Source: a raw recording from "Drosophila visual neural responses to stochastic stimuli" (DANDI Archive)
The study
The authors use two-photon microscopy to image neurons of the motion-detection circuit in the optic lobe of living fruit flies viewing visual stimuli. In some flies, ion channel expression is altered in single cell types, to ask how the timing of excitatory and inhibitory inputs relates to the speed tuning of motion detection.

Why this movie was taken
It is one of many recordings in the collection, here from a female control fly with no manipulation listed (Tm3_GC6f); it was not chosen for what it shows and may be uneventful. Tm3 neurons, excitatory medulla inputs to the T4 motion-detecting cells, express GCaMP6f (greyscale, brighter when calcium rises). Single panel. Four raw frames are averaged per movie frame, about 0.31 s apart, for about 60 s from mid-session (stated rate 13 Hz; the series header says 3 Hz, taken to be an error). The stimulus during this clip is not stored. Stored frames appear already motion-corrected, so jumps or black margins may remain; bleaching is uncorrected. Smoothed by 1 px, fixed contrast, enlarged 2x; orientation may be rotated or mirrored. Stripes or uniform flicker are probably stray stimulus light. Scale not recorded.

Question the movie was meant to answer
Does calcium in Tm3 neurons of a control fly change over time during a visual stimulation session, and if so, where and how fast?

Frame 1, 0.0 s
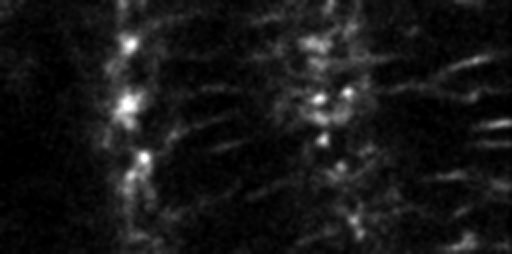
Tm3 neurons carry brightness-increment (ON) signals through the fly's medulla, and here their neurites form two arbor layers joined by thin, roughly parallel fibres that run along the visual columns. The layers are a narrow one with intense varicosities and a broader, more scattered one, with more fibres continuing beyond the broader layer. Tm cell bodies lie in the medulla cortex, outside the neuropil (PMC6797552), and in a similarly framed recording of this fly labelled cell bodies sit just outside the narrow layer. The narrow layer is therefore probably M1, the broader one M5, and the fibres beyond it axons heading for M9-M10.

In other work, Tm3 dendrites in M1 and M5 receive glutamatergic input from L1, glutamatergic and GABAergic inhibition together make the response ON-selective, and the outputs lie in M9/M10 (PMC6845231), where Tm3 contacts T4 dendrites with probably excitatory acetylcholine (PMC5435463). This fly is an unmanipulated control, so the recording samples normal Tm3 calcium dynamics.

At this moment GCaMP6f fluorescence is strongest in a few varicosities in both layers, while the connecting fibres are mostly dim. That could mean higher calcium, but thicker neurites or denser expression would look the same. One frame cannot separate activity from baseline; only changes over time can.

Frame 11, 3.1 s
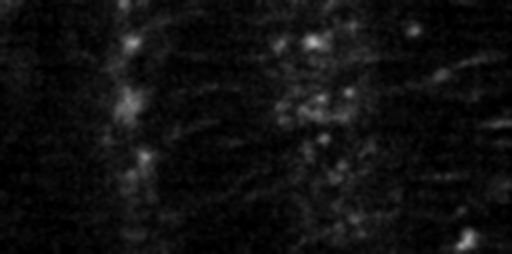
Tm3 calcium is probably high for the first 2.5 s and then drops throughout the labelled arbors. GCaMP6f in the narrow layer's varicosities dips by 0.6 s, recovers by 1.2-1.5 s, dips again at 1.8 s and partly rebounds by 2.5 s. The broader layer and the axon-like fibres dip too, but so do an isolated spot, a thick structure beyond the broader layer and spots at that layer's inner edge, which do not follow the arbors' later fall. A loss that spares nothing looks more like a slight wobble of the brain than a lapse in calcium.

The dimming that ends the interval is different. From 2.5 to 3.1 s the varicosities lose about half their signal and the axon-like fibres more than half, all together, while the isolated spot and thick structure keep theirs. Loss of focus would not pick out the responsive neurites this way, so Tm3 cells across several columns have probably lost their excitation at once. The spots that now stand out in and beyond the broader layer were already there; they seem new because the active neurites around them have faded.

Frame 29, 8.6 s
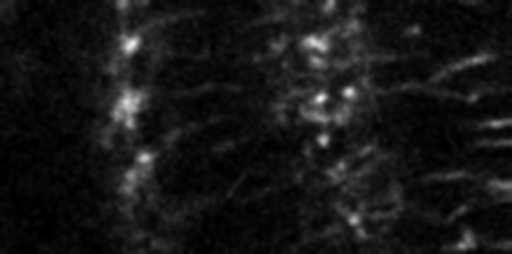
Tm3 calcium falls to a low level for about 4 s and then rises abruptly in both arbor layers and the axons. GCaMP6f in the narrow layer's varicosities decays to near its floor by about 4.0 s, with a time constant of roughly 0.4 s, and stays there to 7.4 s. Such a fall suits withdrawn excitation followed by calcium clearance and sensor decay. The same varicosities and fibres remain recognisable in place, and the isolated spot, thick structure and inner-edge spots hold their brightness, so neither a new focal plane nor lost illumination explains the quiet phase.

At 7.7 s the varicosities double within a frame, and by 8.6 s they reach about three times the low level. The broader layer's bright spots and the axon-like fibres rise with them by about the same factor. Returning excitation that opens voltage-gated calcium channels in many Tm3 cells would do this; the stimulus is not stored, so its nature is unknown. The steady structures weaken briefly near 8.0 s, which points to a small movement at the onset, too small to produce a threefold rise.

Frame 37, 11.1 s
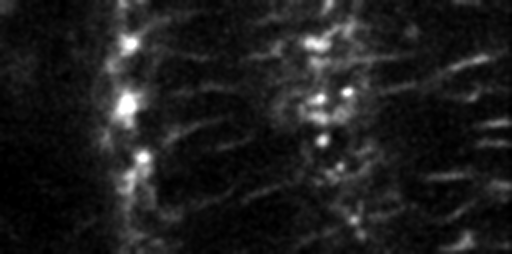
Tm3 calcium probably climbs further through this active phase, more in the narrow layer than elsewhere. GCaMP6f in its varicosities rises unevenly from 8.6 to 9.8 s, sags at 10.2 s, and by 10.8 to 11.1 s is about 55% above its 8.6 s level. The late rise is shared by separate varicosities along the layer, while the broader layer's bright spots gain about a quarter and the axon-like fibres about a fifth. The isolated spot, thick structure and inner-edge spots do not brighten overall, so focus explains little of it.

If the narrow layer is M1, this is a dendritic arbor that receives L1 input, and a slow climb could mean that repeated ON drive lets calcium accumulate there. Synchrony across columns fits a shared visual input, though the stimulus is unknown. The 10.2 s sag is deeper in the varicosities than in the fibres or the steady structures, so part of it may be calcium, but it is too brief to call a separate response.

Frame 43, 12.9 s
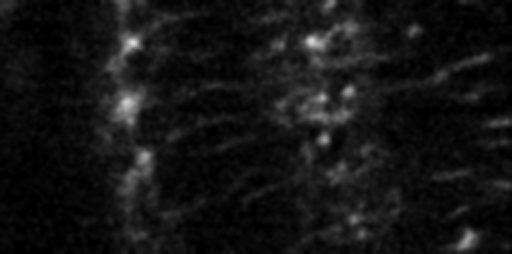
Tm3 calcium probably stays high until about 12.6 s and then starts to fall across all the labelled neurites. GCaMP6f in the narrow layer's varicosities peaks at 11.4 s, drops by about a third to 12.0 s and regains some signal by 12.6 s. The broader layer's spots and the axon-like fibres lose about a quarter over the same drop, and so do the isolated spot, thick structure and inner-edge spots, which brighten again at 12.6 s. A dip shared with structures that do not otherwise respond is mostly a small brain movement, so it says little about calcium.

The sharper dimming at 12.9 s is better evidence. Varicosities, broader-layer spots and fibres each lose about a third between two frames, while the isolated spot and thick structure hardly dim. A change of focus would not spare only the unresponsive structures. Excitation has probably been withdrawn from many Tm3 cells at once, about 10 s after the fall that began near 2.8 s.

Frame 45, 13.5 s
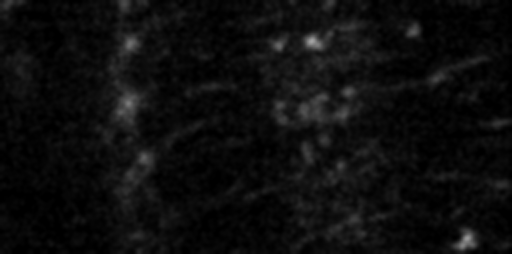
Tm3 calcium falls quickly as this second quiet phase sets in. GCaMP6f in the narrow layer's separate varicosities drops together, by a third to 13.2 s and to about half its 12.9 s level by 13.5 s, while the layer keeps its outline. The broader layer's responsive spots and the axon-like fibres lose as much or slightly more in the same 0.6 s. The decay has a time constant of roughly 0.4 s, compatible with excitation ending abruptly, calcium being pumped out, and GCaMP6f unbinding it; any faster change in Tm3 voltage would be hidden.

The spots at the broader layer's inner edge, the isolated spot and the thick structure lose only a few percent. They stand out because the active neurites around them fade, as they did in the quiet phase after 3.1 s. Their constancy argues that the same plane is still in view, so the loss of signal is better read as falling calcium in Tm3 than as the tissue moving. What these steady structures are is unknown; they could be unresponsive processes or autofluorescent material.

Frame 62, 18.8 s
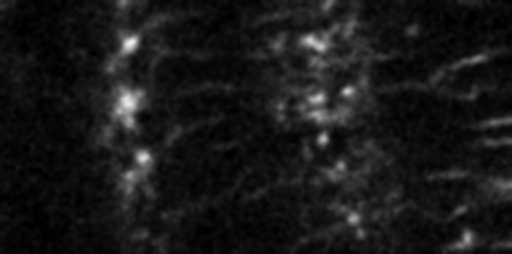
Tm3 calcium stays low for about 4 s, then rises abruptly in both arbor layers and the axons. GCaMP6f in the narrow layer's varicosities reaches its floor by about 14 s and then varies little, lowest near 16.6-16.9 s. With excitation withdrawn, calcium would sit near rest, and GCaMP6f would report little more than baseline. The steady structures keep their brightness, drifting down by only about a tenth.

At 17.8 s the varicosities double together, and by 18.8 s they reach about three times the quiet level. The broader layer's spots and the axon-like fibres rise by about as much, as expected when many Tm3 cells depolarize at once. At 18.5 s everything dims briefly, including the isolated spot and thick structure, so that dip is a small movement and not a lapse in calcium.

This onset comes 10.1 s after the one at 7.7 s. Another recording of this fly and recordings of two other control flies show the same alternation of roughly 5 s active and 5 s quiet, so the stimulus protocol is its most likely pacemaker, though the stimulus itself is not stored.

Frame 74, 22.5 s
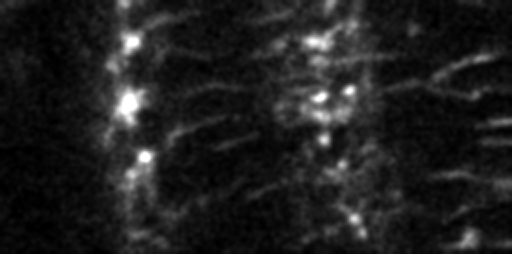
Tm3 calcium probably climbs further during this active phase. GCaMP6f in the narrow layer's varicosities jumps by 19.1 s, slips back at 19.4-20.0 s and then rises in separate swellings together to 22.5 s, about 50% above 18.8 s. GCaMP6f responds within a few hundred milliseconds, so a rise over 2 s is not sensor lag. Sustained or repeated ON drive could let calcium accumulate in many cells at once, as in the climb after the 7.7 s onset.

Movement accounts for part of it. The isolated spot, thick structure and inner-edge spots are slightly weak at 20.0 s and bright at 22.2-22.5 s, so the final frames exaggerate the gain, and the broader layer's sharp rise at 22.5 s is inflated the same way. By 21.5-21.8 s, however, the varicosities are already about 40% above 18.8 s while the steady structures have changed little and the axon-like fibres have gained only about a tenth. A real rise in the narrow layer is therefore likely, but its size at the peak is uncertain.

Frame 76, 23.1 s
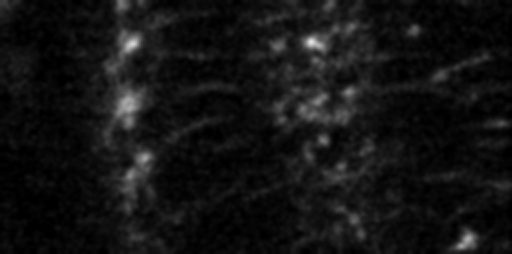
Tm3 calcium begins to fall quickly across both arbor layers and the axons. GCaMP6f in the narrow layer's separate varicosities drops together, by about a quarter at 22.8 s and to roughly half by 23.1 s. The broader layer's responsive spots and the axon-like fibres fall further still, with one branch of the fork nearly lost. The isolated spot and thick structure meanwhile stay as bright as at 22.5 s. A drop confined to the neurites that rose at 17.8 s is what falling calcium predicts: excitation is withdrawn from many Tm3 cells together, then calcium is cleared and the sensor decays.

Falls also began near 2.8 and 12.9 s, so three now lie about 10 s apart, each some 5 s after an onset. Control recordings from this and other flies alternate with the same period, which makes a shared stimulus schedule much more likely than this fly's own rhythm. The clip does not store the stimulus, so which feature of it excites Tm3 remains unknown.

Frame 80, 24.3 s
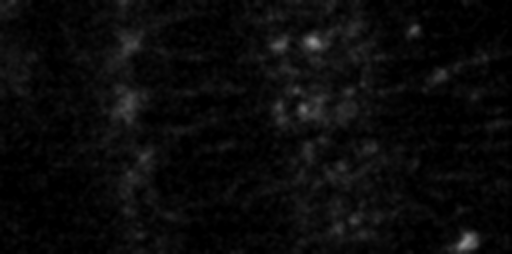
Tm3 calcium keeps falling as the third quiet phase sets in. GCaMP6f in the narrow layer's separate varicosities declines together, step by step, to a faint residue by 24.3 s. The broader layer's responsive spots and the axon-like fibres decline with it and reach their floor at about the same time, so the whole labelled arbor is losing calcium and not one compartment. The fall fits excitation ending, calcium being pumped out and the sensor unbinding it across many columns at once. It has a time constant of roughly 0.7 s, a little slower than the 0.4 s of the falls near 3 and 13 s, so excitation may have tapered off this time.

The isolated spot, thick structure and inner-edge spots lose only about a fifth from their bright moment at 22.8-23.1 s and end near their usual level, so a small movement contributes modestly. The varicosities lose two thirds of their signal over the same 1.2 s, which that movement cannot explain.

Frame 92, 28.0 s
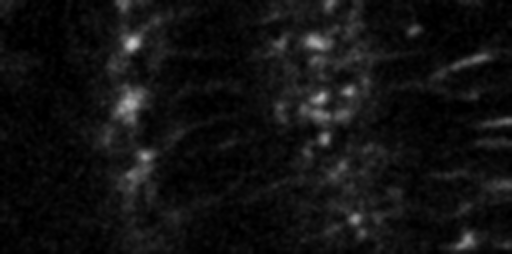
Tm3 calcium stays low for over 3 s, then rises abruptly in both arbor layers and the axons. GCaMP6f in the narrow layer's varicosities varies only slightly through 27.4 s, weakest near 26.2 s, and the broader layer keeps its spot pattern, so the plane is stable and excitation is probably weak.

A first small rise shows at 27.7 s, in the broader layer and fibres as much as in the varicosities. By 28.0 s the varicosities are at about twice the low level, and the axon-like fibres and the broader layer's responsive spots have at least doubled too. Such a shared rise fits excitation opening voltage-gated calcium channels in many Tm3 cells at once. The isolated spot, thick structure and inner-edge spots weaken at 27.7 s and are back to their usual level at 28.0 s, which marks a small movement around the onset but leaves the doubling to calcium.

Onsets near 7.7, 17.8 and 28.0 s are about 10 s apart, with roughly half of each cycle active. That regularity, shared with other control recordings, points to alternating stimulus epochs that Tm3 follows.

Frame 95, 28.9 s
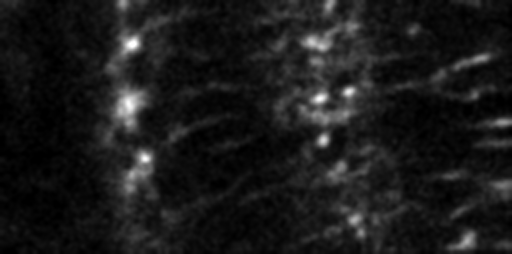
Tm3 calcium keeps rising into the third active phase, and the rise involves the whole labelled arbor. GCaMP6f in the narrow layer's separate varicosities brightens together, most by 28.3 s and less by 28.6 and 28.9 s. The broader layer's responsive spots and the axon-like fibres gain by nearly the same proportion, more than half over 0.9 s. A fast rise that then slows would fit excitation opening calcium channels in many Tm3 cells, with the sensor approaching a new balance between calcium entry and removal.

The isolated spot, thick structure and inner-edge spots change only by about a tenth meanwhile, so refocusing cannot supply a gain this large. The fork's second branch and the column fibres become visible at their earlier positions; they are probably the same neurites brightening as calcium enters them. The steady spots look weaker only because their active neighbours now outshine them. Calcium therefore seems to rise at about the same time in dendritic arbors and axons, at a resolution of 0.3 s.

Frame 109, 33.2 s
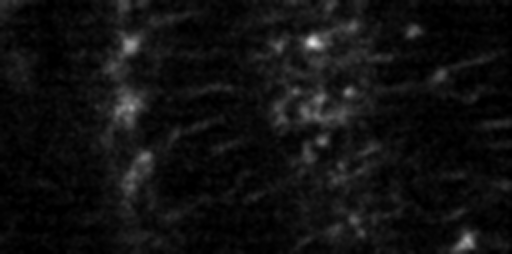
Tm3 calcium probably stays high but uneven for about 4 s, then falls throughout the labelled arbors. GCaMP6f in the narrow layer's separate varicosities rises to 29.5 s, dips together by about a quarter at 29.8-30.2 s, recovers by 30.8 s and peaks near 31.4 s. The isolated spot and thick structure are nearly unchanged into this dip, while the broader layer's spots and the axon-like fibres lose about a sixth, so a brief lapse in shared excitation is a better explanation than movement. Signal then stays high through 32.6 s, although the steady structures brighten near 31.1-31.4 s and probably exaggerate the peak.

At 32.9 and 33.2 s varicosities, broader-layer spots and fibres all fade abruptly, the fibres most. The isolated spot and inner-edge spots hold their brightness and the thick structure dims only slightly, so excitation has probably ended again, followed by calcium clearance. Falls near 2.8, 12.9, 22.8 and 32.9 s now make an activity cycle of about 10 s firm.

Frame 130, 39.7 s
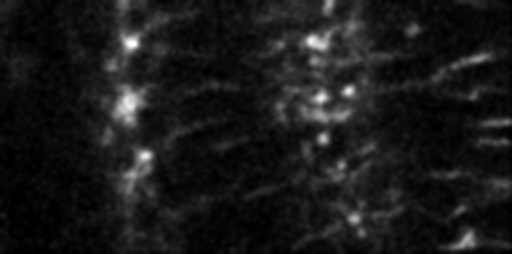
Tm3 calcium falls to its low level, stays there for over 3 s and rises again at 37.8 s. GCaMP6f in the narrow layer's varicosities decays by about 34 s and remains faint through 37.5 s. The thick structure and the isolated spot change far less, so lost illumination is unlikely and weak excitation explains the quiet phase.

At 37.8 s the varicosities double within a frame, together with the broader layer's responsive spots and the axon-like fibres, as many Tm3 cells depolarize at once. This onset comes about 10 s after the one near 28.0 s, keeping the cycle. A dip at 38.5 s is shared with the isolated spot and thick structure and is probably movement.

From 38.8 to 39.7 s the varicosities gain about a third more while the axon-like fibres and broader-layer spots hardly change. The steady structures brighten even more strongly over the same 0.9 s, so the tissue was moving slightly, and this second step cannot be credited to calcium with confidence.

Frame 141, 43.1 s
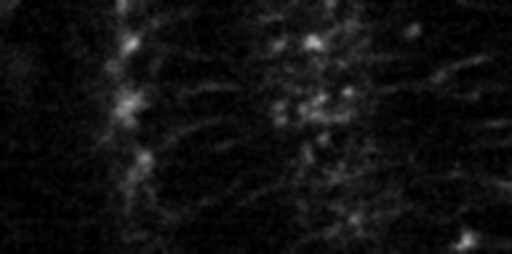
Tm3 calcium probably climbs late in this active phase and then falls as excitation ends. GCaMP6f in the narrow layer's separate varicosities drops at 40.0 s, stays lower to 40.9 s and climbs by about 60% to 41.8 s. The drop at 40.0 s is shared with the isolated spot and thick structure, so it is mostly movement. The climb is not: those structures gain only about a tenth, and the broader layer's spots and axon-like fibres about a sixth. Calcium therefore probably rises more in the narrow layer, presumably M1, as ON drive strengthens.

At 42.2-42.5 s varicosities, fibres, isolated spot and thick structure all dim together and at 42.8 s they recover, another movement and not a calcium change. At 43.1 s the pattern differs: the varicosities, broader-layer spots and fibres lose about half their signal between two frames, while the isolated spot and thick structure lose only about a tenth. Excitation has probably ended for the fifth time, about 10 s after the last fall.

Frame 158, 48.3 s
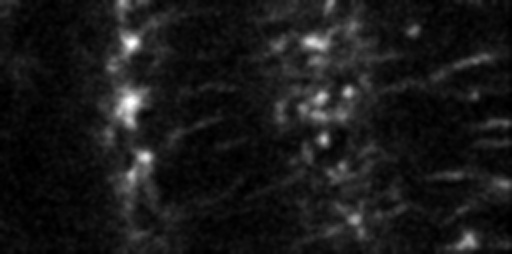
Tm3 calcium decays quickly, stays low for over 3 s, then surges within a second across the labelled arbors. GCaMP6f in the narrow layer's separate varicosities falls together to near its floor by 44.0 s, with a time constant of roughly 0.4 s, and varies little through 47.4 s. The thick structure, the isolated spot and the inner-edge spots hold up much better, so the same plane stays in view and excitation is probably weak.

At 47.7 s the varicosities double, and by 48.0 s they reach about three times the quiet level. The broader layer's responsive spots and the axon-like fibres rise by about the same factor. The isolated spot and thick structure barely change through these first 0.6 s, so movement plays little part. This is one of the clearest calcium onsets in the recording: renewed drive opens calcium channels in Tm3 cells across several columns at once. By 48.3 s the steady structures brighten too, so the last part of the gain may be slightly exaggerated. The onset comes 9.9 s after the one at 37.8 s, keeping the cycle.

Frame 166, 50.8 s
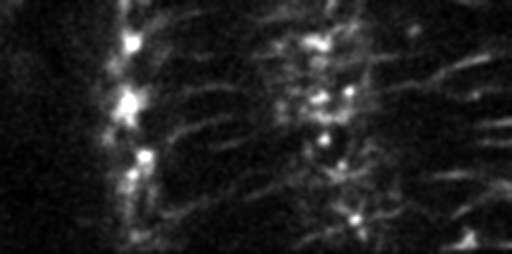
Tm3 calcium probably climbs in steps during the fifth active phase, reaching the highest level so far at its end. GCaMP6f in the narrow layer's separate varicosities weakens slightly at 48.6 s, recovers by 49.2 s, changes little through 49.8 s, then brightens together to 50.8 s. The first part of this late rise, from 49.8 to 50.2 s, adds nearly a fifth while the isolated spot, thick structure and inner-edge spots stay level overall. Stronger drive opening calcium channels in Tm3 cells across several columns would fit, and the broader layer's spots and axon-like fibres gain less over the same step.

From 50.5 s the steady structures brighten as well, by about a fifth, so a small movement exaggerates the final peak and its height does not measure calcium alone. The broader layer gains nearly half over the whole interval, almost as much as the narrow layer.

This phase lacks the dip near 2 s after onset seen at 10.2 and 29.8 s, so those dips are probably not a fixed response to each epoch.

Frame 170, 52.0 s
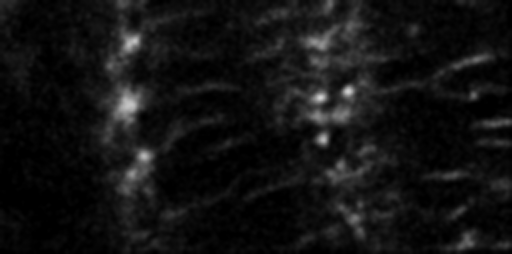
Tm3 calcium cannot be followed reliably through this interval, because the brain probably moves slightly late in the fifth active phase. GCaMP6f in the narrow layer's separate varicosities holds to 51.1 s, drops together by 51.4 s, changes little at 51.7 s and drops again by 52.0 s, to half its peak. The broader layer's spots lose about a third and the axon-like fibres about a quarter. The isolated spot, thick structure and inner-edge spots fall at the same two steps, to less than half their own peak. Those structures scarcely follow the 10 s activity cycle, so a change this strong in them marks a movement, probably in depth.

The tissue had been in an unusually bright position at 50.5-51.1 s, which makes the fall look larger. Some loss of calcium may be hidden in it, since excitation could be waning toward the end of an epoch, but nothing here isolates that part. Neurites remain well above their quiet-phase level at 52.0 s, so Tm3 cells are probably still excited.

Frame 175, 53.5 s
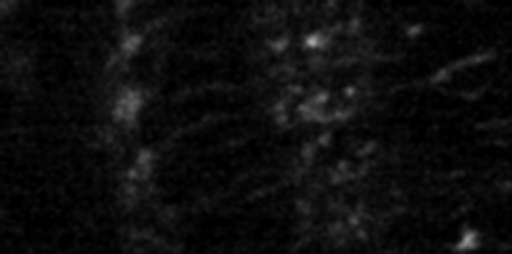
Tm3 calcium falls as the sixth quiet phase begins, after a brief rebound that is largely movement. GCaMP6f in the narrow layer's separate varicosities weakens at 52.3 s, brightens together by 52.6 s and stays high at 52.9 s. The isolated spot and thick structure brighten over the same frames, so the tissue is probably returning from its position at 52.0-52.3 s and the rebound says little about calcium.

By 52.9 s the axon-like fibres have already lost about a third and the broader layer's spots about a quarter, although the steady structures are still brightening. Calcium has therefore probably begun to fall, with the movement propping up the varicosities for one more frame. At 53.2 and 53.5 s varicosities, broader-layer spots and fibres all drop steeply, while the isolated spot and thick structure lose much less. Withdrawn excitation and calcium clearance explain this fall well. It comes about 10 s after the fall near 43 s, so the activity cycle continues.

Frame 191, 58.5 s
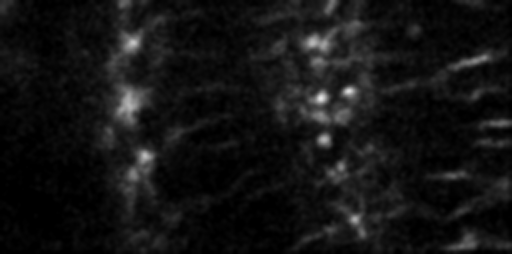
Tm3 calcium stays low for over 3 s, then rises within a second in both arbor layers and the axons. GCaMP6f in the narrow layer's separate varicosities dims a little further by 54.5 s and shows no clear response through 57.5 s. The broader layer keeps its spot pattern and the thick structure holds its brightness, so the plane is stable and weak excitation with little calcium entry explains the quiet phase.

At 57.8 s the varicosities nearly double, and by 58.5 s they reach about two and a half times the low level. The broader layer's responsive spots and the axon-like fibres rise nearly threefold, in the same frames and positions as before. Returning excitation that depolarizes many Tm3 cells would do this. The isolated spot, thick structure and inner-edge spots weaken by about a fifth at the onset, so the tissue shifts slightly; that shift would mask some of the rise if the neurites dim with them, and cannot create it.

This onset comes 10.1 s after the one at 47.7 s, in step with the cycle.

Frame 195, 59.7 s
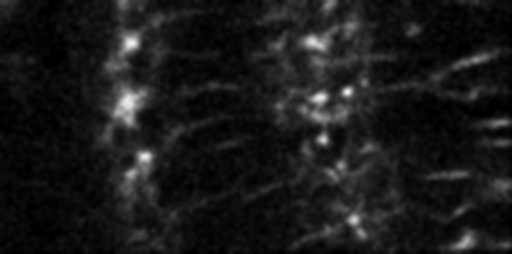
Tm3 calcium stays high as the sixth active phase continues, but its finer changes here cannot be separated from movement. GCaMP6f in the narrow layer's separate varicosities dips slightly at 58.8 s, jumps together by 59.1 s to well above its 58.5 s level, then eases and stays high to 59.7 s. The jump is also present in the broader layer's spots and the axon-like fibres, by a third or more, and in the isolated spot, thick structure and inner-edge spots, by about as much. A step shared with structures that do not follow the activity cycle is mostly the tissue recovering from the small shift at the onset.

The varicosities end about a third above their 58.5 s level and the fibres and broader-layer spots about a sixth. Some continued calcium entry is therefore possible, as in the climbs of earlier active phases.

The minute supports strong, synchronous calcium rises and falls in Tm3 arbors and axons on a cycle of about 10 s. Without stimulus timing, which feature of the stimulus drives them remains unresolved.

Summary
Tm3 neurons carry brightness-increment signals through the fly medulla. In other work they receive L1 input in M1 and M5 and have outputs in M9/M10 (PMC6845231), where they contact T4 motion detectors with acetylcholine (PMC5435463). Here the narrow layer is probably M1 and the broader one M5, because in another recording of this fly cell bodies lie just outside the narrow layer; the fibres beyond M5 are then axons heading for M9-M10.

Over the minute, Tm3 alternates between active and quiet phases of about 5 s each. GCaMP6f rises near 7.7, 17.8, 28.0, 37.8, 47.7 and 57.8 s and starts to fall near 2.8, 12.9, 22.8, 32.9, 43 and 53 s. Varicosities, broader-layer spots and axon-like fibres all change three- to fourfold and together, and the same neurites stay in place. An isolated spot, a thick structure and spots at M5's inner edge hardly change. The alternation is therefore mainly calcium, not a change of depth.

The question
Yes. Tm3 calcium changes strongly, across all columns in view and in both arbor layers and the axons. Onsets double the signal within about 0.3 s; the clearest is 47.4-48.0 s, when the steady structures barely change. Falls have time constants of about 0.3-0.7 s, mostly near 0.4 s, close to sensor speed and the 0.3 s frame interval, so Tm3 voltage could change faster.

Another recording of this fly and two other control flies alternate with the same period of about 10 s. Alternating stimulus epochs are the most likely pacemaker, but the stimulus is not stored, so the effective feature is unknown.

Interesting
1. Within active phases the narrow layer often climbs for 3-4 s, by about a third on average, while axons gain less. Calcium could accumulate in M1 under sustained drive, or adaptation could differ along the cell. Small movements distort some climbs, so confidence is moderate. Repeated identical stimuli with a calcium-insensitive red marker would test it.

2. Brief dips during active phases, near 0.6, 18.5, 42.2 and 52.0-52.3 s, also affect the steady structures, so they are probably small brain movements. These are larger in active than in quiet phases, so the stimulus may make the fly move. Behaviour video would show this.

3. The dip at 29.8 s affects Tm3 neurites much more than the steady structures and may be a real lapse in shared drive. Dips do not recur at a fixed time after onset, as expected if the stimulus varies from epoch to epoch, but stimulus logs are needed to tell.

